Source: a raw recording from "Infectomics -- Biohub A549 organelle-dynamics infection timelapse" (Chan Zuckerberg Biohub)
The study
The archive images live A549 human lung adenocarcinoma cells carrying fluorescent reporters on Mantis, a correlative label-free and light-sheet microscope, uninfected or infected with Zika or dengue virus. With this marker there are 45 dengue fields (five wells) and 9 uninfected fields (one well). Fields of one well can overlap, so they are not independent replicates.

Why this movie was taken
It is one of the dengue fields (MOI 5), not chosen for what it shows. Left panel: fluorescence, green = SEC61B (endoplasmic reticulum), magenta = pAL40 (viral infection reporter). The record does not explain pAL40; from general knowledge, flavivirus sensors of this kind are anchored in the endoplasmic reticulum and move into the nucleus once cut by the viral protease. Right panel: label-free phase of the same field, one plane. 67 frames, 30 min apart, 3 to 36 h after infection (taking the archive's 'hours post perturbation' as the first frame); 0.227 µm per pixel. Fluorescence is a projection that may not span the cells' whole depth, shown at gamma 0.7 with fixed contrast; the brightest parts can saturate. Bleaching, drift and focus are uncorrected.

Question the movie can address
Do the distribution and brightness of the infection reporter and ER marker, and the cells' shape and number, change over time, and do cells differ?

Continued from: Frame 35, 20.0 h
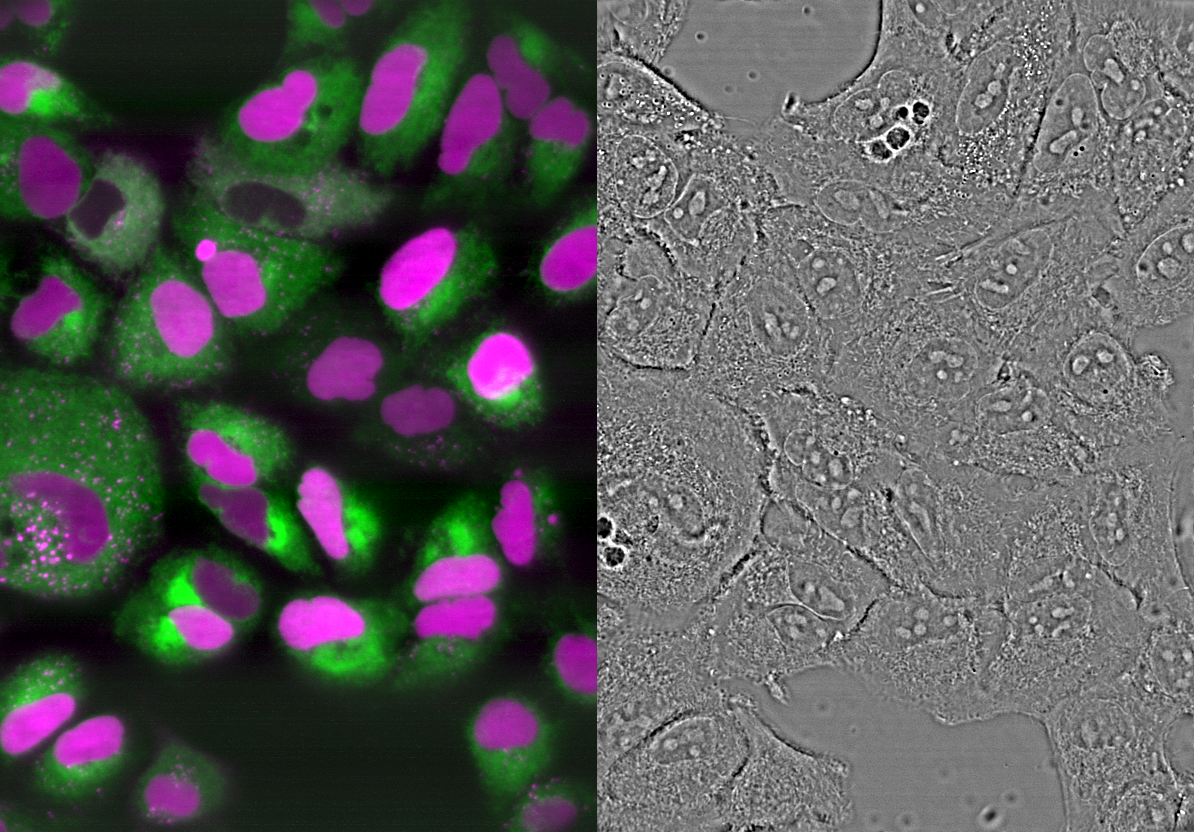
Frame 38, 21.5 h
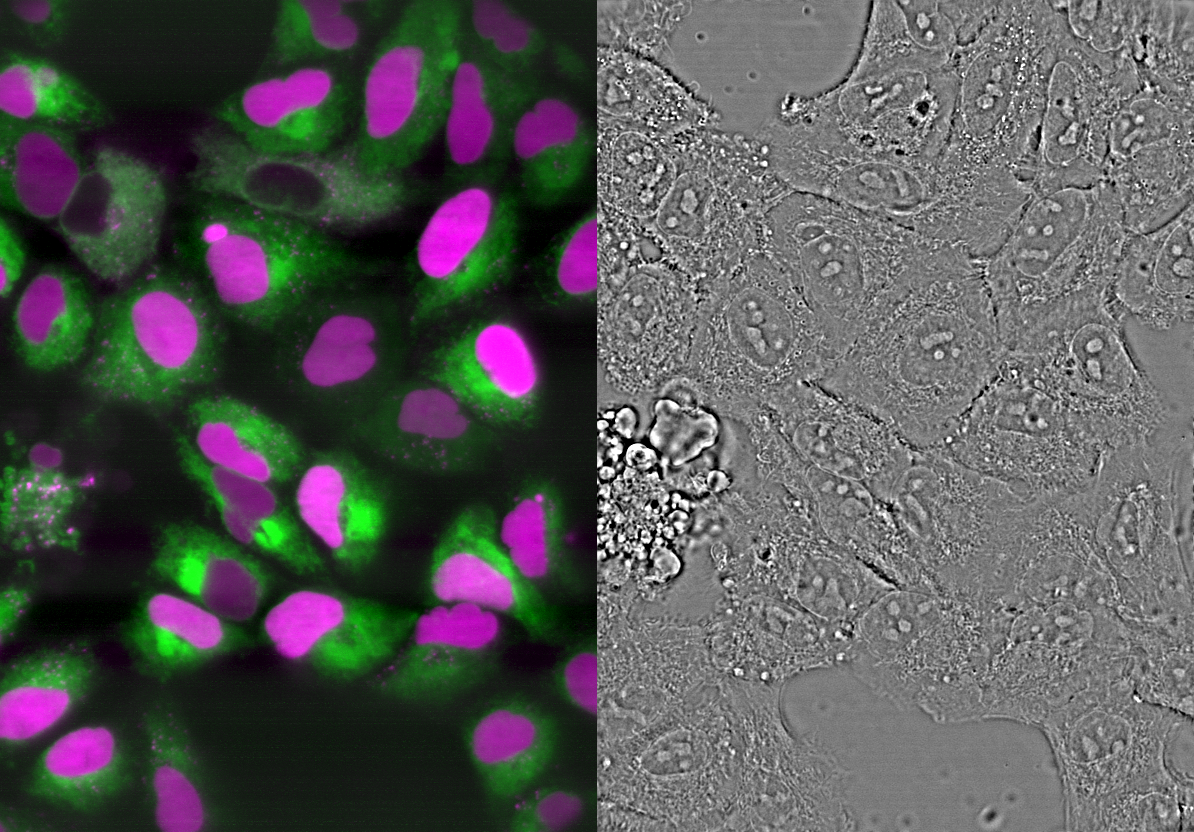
The large left cell dies abruptly, the first clear death here. At 20.5 h it is still spread, with SEC61B throughout its cytoplasm and pAL40 puncta. By 21.0 h it has collapsed, trailing retraction fibres and big blebs, and by 21.5 h it has broken into a cluster of vesicles with faint SEC61B and scattered pAL40. Rapid contraction and blebbing resemble apoptosis, although lytic death could follow or look similar, and no death marker is present. This cell's nucleus had filled to about five times its 9.5 h level, without division, and had held that signal for about four hours, so death came well after reporter release. Its signal was still far below that of the brightest surviving cells, so the level does not predict who dies; its unusual size and pre-existing stress may matter as much as virus.

Its refractile vesicles preceded the collapse, but the upper cell's similar vesicles have shrunk to a remnant by 21.5 h while that cell stays spread. They are therefore not a reliable sign of imminent death.

Cells with intense nuclear pAL40 stay spread with visible nucleoli, and the dark-nucleus pair still excludes it. Perinuclear SEC61B patches persist.

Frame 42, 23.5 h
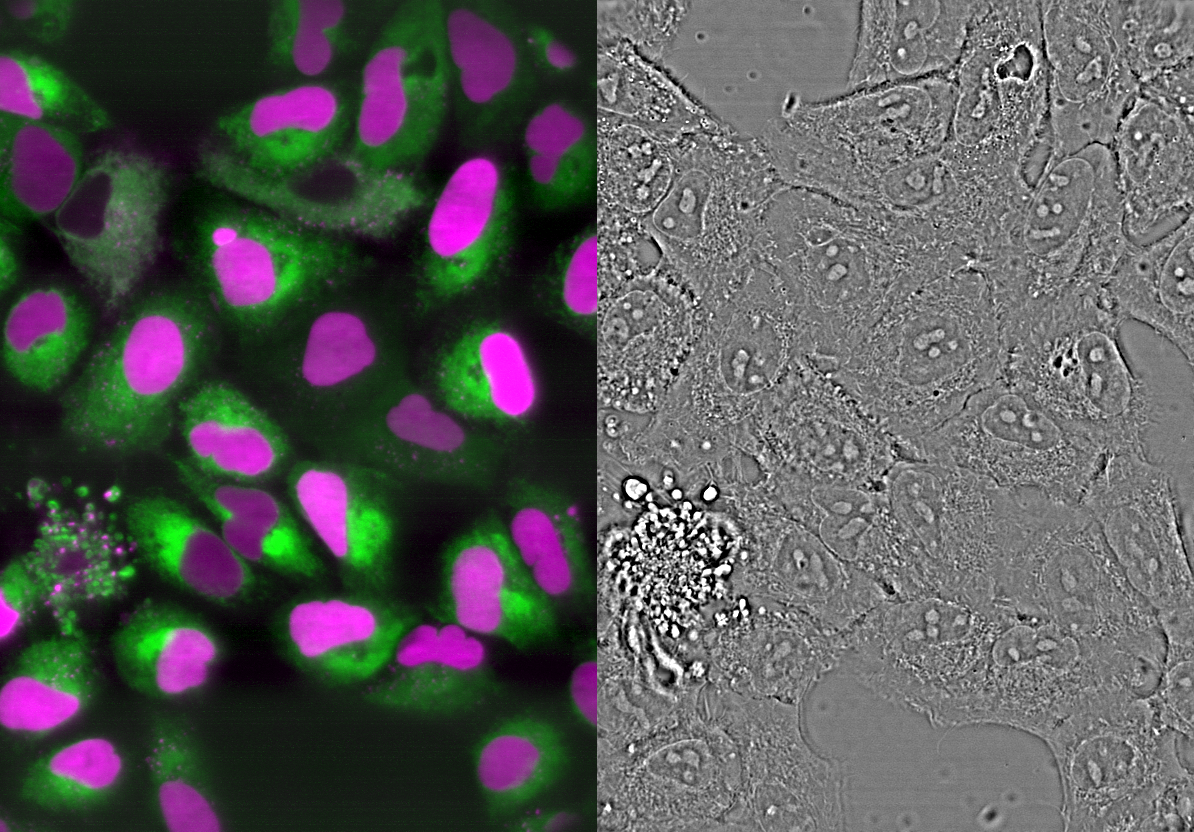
The dead left cell goes on fragmenting: its large blebs and pAL40-positive nuclear remnant disappear, leaving small vesicles, many rimmed by SEC61B, with scattered pAL40 aggregates. Its ER has probably vesiculated, and some vesicles could be apoptotic bodies. Its neighbours stay attached and spread. Far from it, a second cell probably dies at the upper right edge: a cell with a pAL40-positive nucleus at 21.5 h is replaced at 22.0 h by a refractile granular mass with only faint pAL40 specks, mostly out of view by 22.5 h.

The perinuclear SEC61B patches prove changeable. In the dim pair's lower cell, the compact patch loosens into a wider crescent, while its sister's stays dense in a nuclear notch. That need not argue against virus, because flavivirus replication compartments also move and merge as ER clusters near the nucleus (PMC10754076). In an intense lower-edge cell, the nucleus pinches into a lobe beside its patch by 23.0 h, then looks rounder by 23.5 h without losing pAL40: reversible deformation, probably from crowding or cytoskeletal force, not division.

The upper cell still has two vesicles at 22.0 h, which go by 23.5 h. Its neighbour gains a SEC61B-excluding vacuole that indents its nucleus. The dark-nucleus pair still excludes pAL40.

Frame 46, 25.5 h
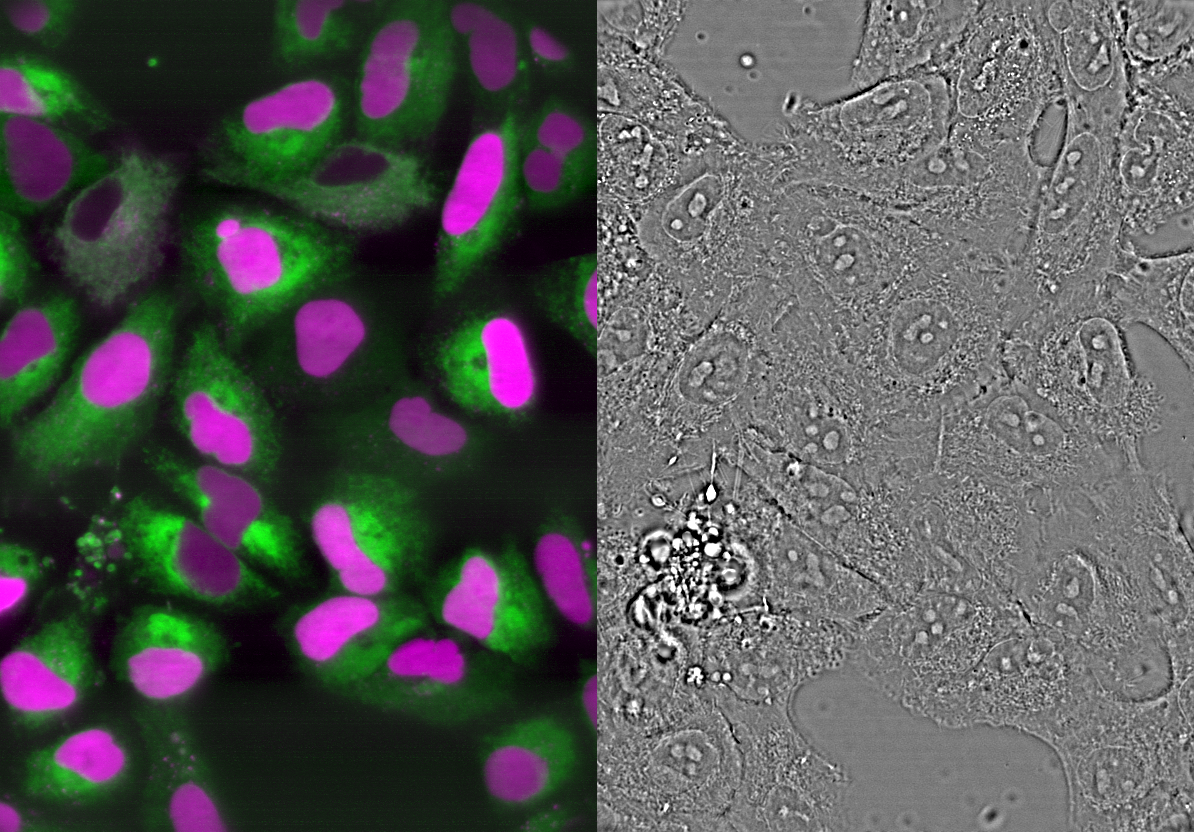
The infected culture is mostly reshaping, with no new division or death in view, and pAL40 stays where it was: intense nuclei remain filled and the dark-nucleus pair still excludes it. Sustained nuclear reporter is therefore compatible with intact, spread cells for many hours.

The dead cell loses most of its SEC61B-positive vesicles and pAL40 aggregates, while a compact refractile remnant persists in phase. Its membranes probably rupture, disperse or detach; uptake by neighbours is possible, but not shown.

In the neighbouring lower-edge cell, the notched nucleus becomes a smooth oval by 25.0 h, with the dense SEC61B patch staying against it. A second cell's wedge-shaped nucleus curves around its patch, which spreads and softens by 25.5 h. Such flexible coupling suggests cytoskeletal organisation around the nucleus, perhaps at the centrosome, though virus-remodelled ER could be included.

The vacuole in the upper cell's neighbour breaks into smaller vesicles at 24.0 h and is gone by 25.5 h as its nuclear indentation eases, so this stress, if it is one, is again reversible.

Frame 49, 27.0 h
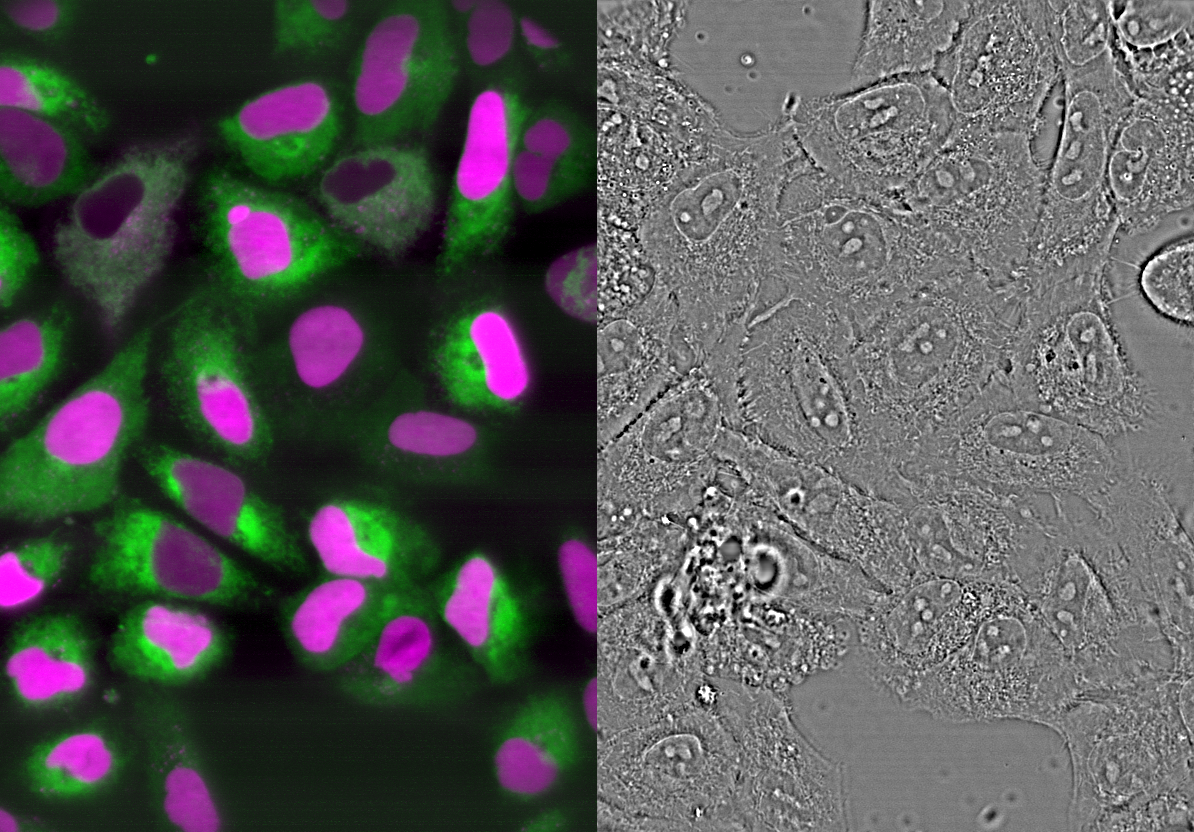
The ER and nucleus move as a unit in the pAL40-positive cell just below the dim pair. Its dense SEC61B patch passes from above the nucleus at 25.5 h, round its left side at 26.5 h, toward its underside by 27.0 h, while the nucleus shifts to the opposite side and becomes temporarily lobed. Most of a half-turn in 1.5 h shows that the patch is not fixed in place, but the motor is unknown. Microtubule motors around a centrosome could turn nucleus and ER together; in other work, however, Zika replication compartments drift to the nucleus at only about 0.04 µm per minute and without microtubules or actin (PMC10754076), so a viral compartment carried by the turning cell body fits as well. pAL40 stays inside, so the envelope tolerates this strain.

A cell at the far right edge rounds up between 26.5 and 27.0 h, with pAL40 spread through it, SEC61B irregular and fine retraction fibres. Earlier divisions began this way, so mitosis is likely, but death remains possible.

The dead cell's remaining SEC61B vesicles almost vanish by 26.5 h, while its refractile remnant persists. The dim pair draws apart, and the dark-nucleus cells still exclude pAL40.

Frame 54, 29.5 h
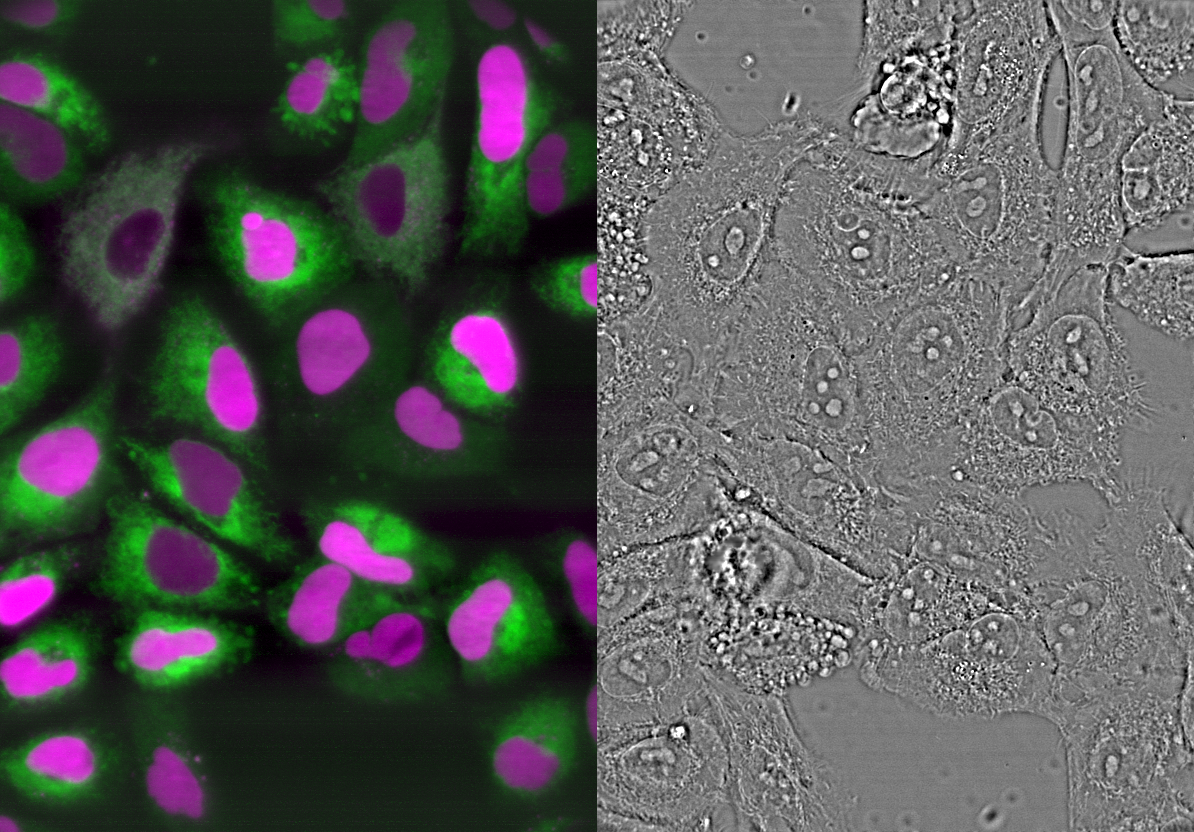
An upper cell with a pAL40-filled nucleus dies abruptly. It is the cell whose vesicles came and went earlier, and it is still spread at 29.0 h, though dark vesicles sit near its nucleus again. By 29.5 h it has collapsed and blebbed, its SEC61B network is broken into clumps, and its shrunken nucleus still holds pAL40. Apoptosis with an initially retained nuclear barrier fits, but is unproven. Like the large left cell, it had carried nuclear reporter for hours. Many equally or more strongly positive cells remain spread, so nuclear reporter alone does not set the time of death.

The rounded right-edge cell has a compact, refilled nucleus by 27.5 h and then flattens, favouring mitosis with its sister out of view.

In the cell below the dim pair, the SEC61B patch stops circling and the nucleus bends over it. Its cytoplasm becomes coarsely vesicular, with SEC61B droplets at its margin, perhaps early stress. A lower-edge nucleus keeps a pAL40-filled side lobe that appeared by 27.5 h.

The left cell's remnant compacts against the dim pair, perhaps being engulfed. The dark-nucleus pair remains darkest.

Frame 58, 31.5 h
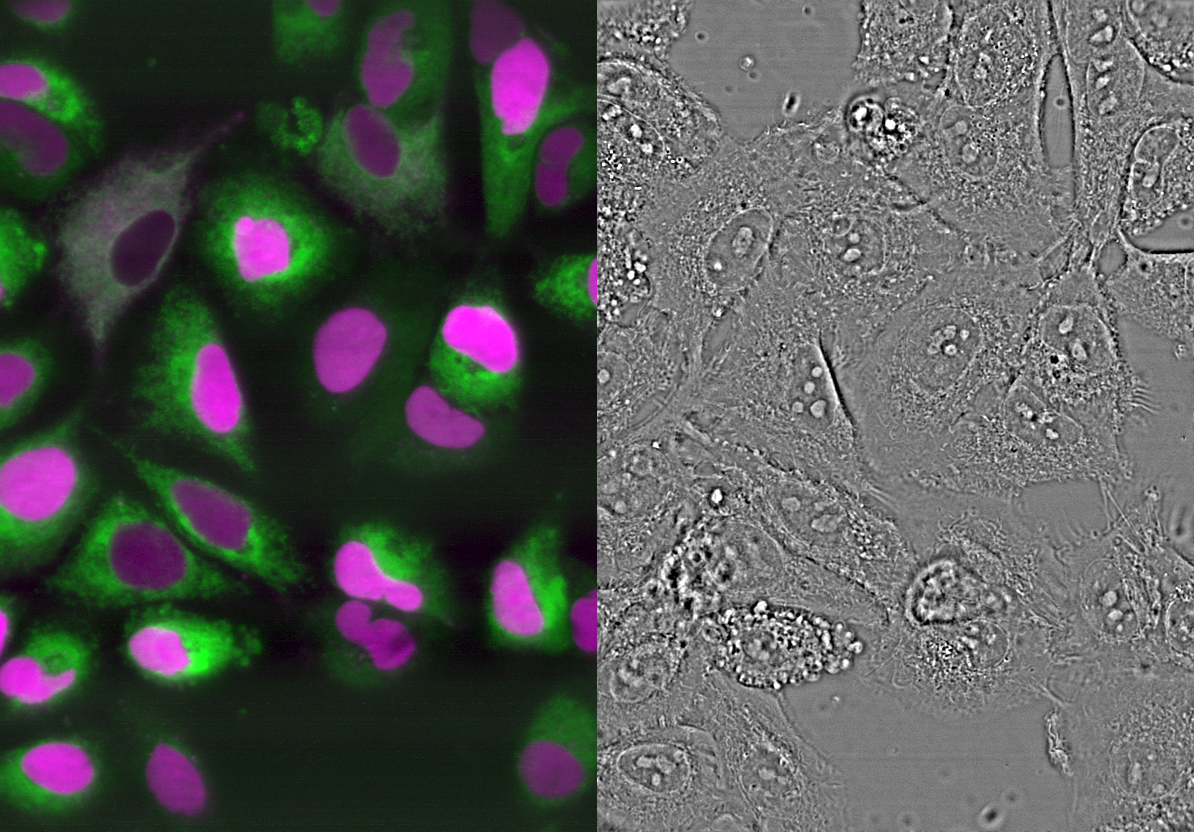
A second strongly pAL40-positive cell dies, this time in the lower-edge cluster. Its large nucleus is still filled and smooth at 30.0 h, but by 30.5 h the cell has collapsed into a refractile granular body with only faint SEC61B and pAL40, nearly gone by 31.0 h. Losing nuclear reporter within 30 min implies that the nuclear and plasma membranes failed together or in quick succession, so lytic death is plausible, though a brief apoptotic phase could fall between frames. The upper dying cell also lost its nuclear pAL40 by 30.0 h while SEC61B clumps remain, so its nuclear barrier outlasted collapse only briefly.

The remnant lies against two neighbours whose nuclei become more deeply lobed yet keep pAL40, probably squeezed by it or beginning to engulf it. The vesicular cell below the dim pair contracts but survives, arguing for slower stress.

The right-hand dark-nucleus cell now gains nuclear pAL40 without dividing, possibly late cleavage; its counterpart stays dark.

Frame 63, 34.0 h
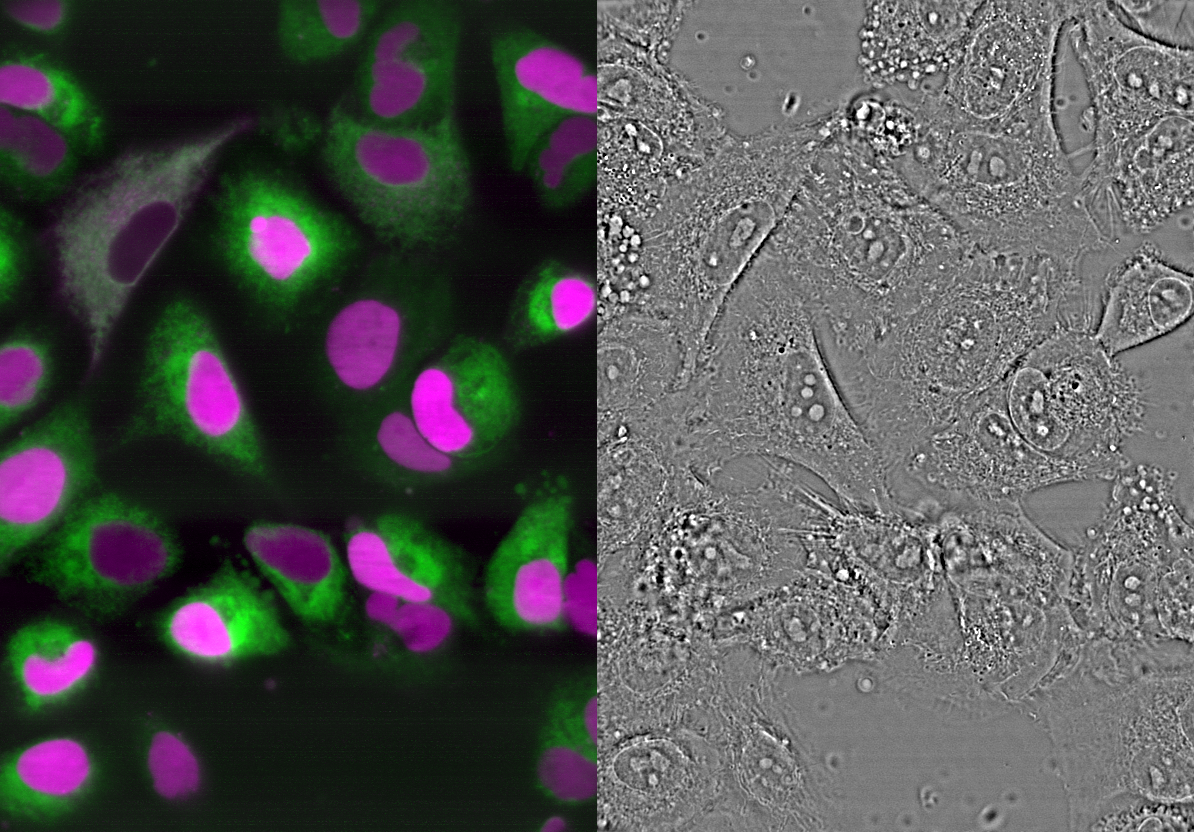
PAL40 continues to move into the nucleus of the right-hand former dark-nucleus cell without division: its nuclear signal climbs by about two thirds between 31.5 and 34.0 h as its cytoplasm loses the pAL40 overlapping SEC61B. Its left counterpart still excludes pAL40. The two are sisters from the 4 h division, with the same reporter inheritance and imaging history, so their divergence points to something acquired afterwards. Late proteolytic release fits best, probably from later infection or slower protease build-up in one sister.

No cell clearly divides or dies. An intense pAL40 cell withdraws its tail by 32.5 h, becomes sharply rounded and gains vacuoles; its bean-shaped nucleus swings from above its SEC61B region to beside it by 33.5 h. A crescent-shaped neighbouring nucleus presses against it. The neighbour may be engulfing it, as in entosis, but simple overlap is possible.

The vesicular cell respreads by 34.0 h with smoother cytoplasm, so its stress was reversible. The upper dim cell releases its rear, leaving retraction fibres, and squeezes toward the lower-edge cluster; its brief nuclear lobe resolves while pAL40 stays low. The lower-edge corpse disperses, while the upper corpse loses most of its SEC61B.

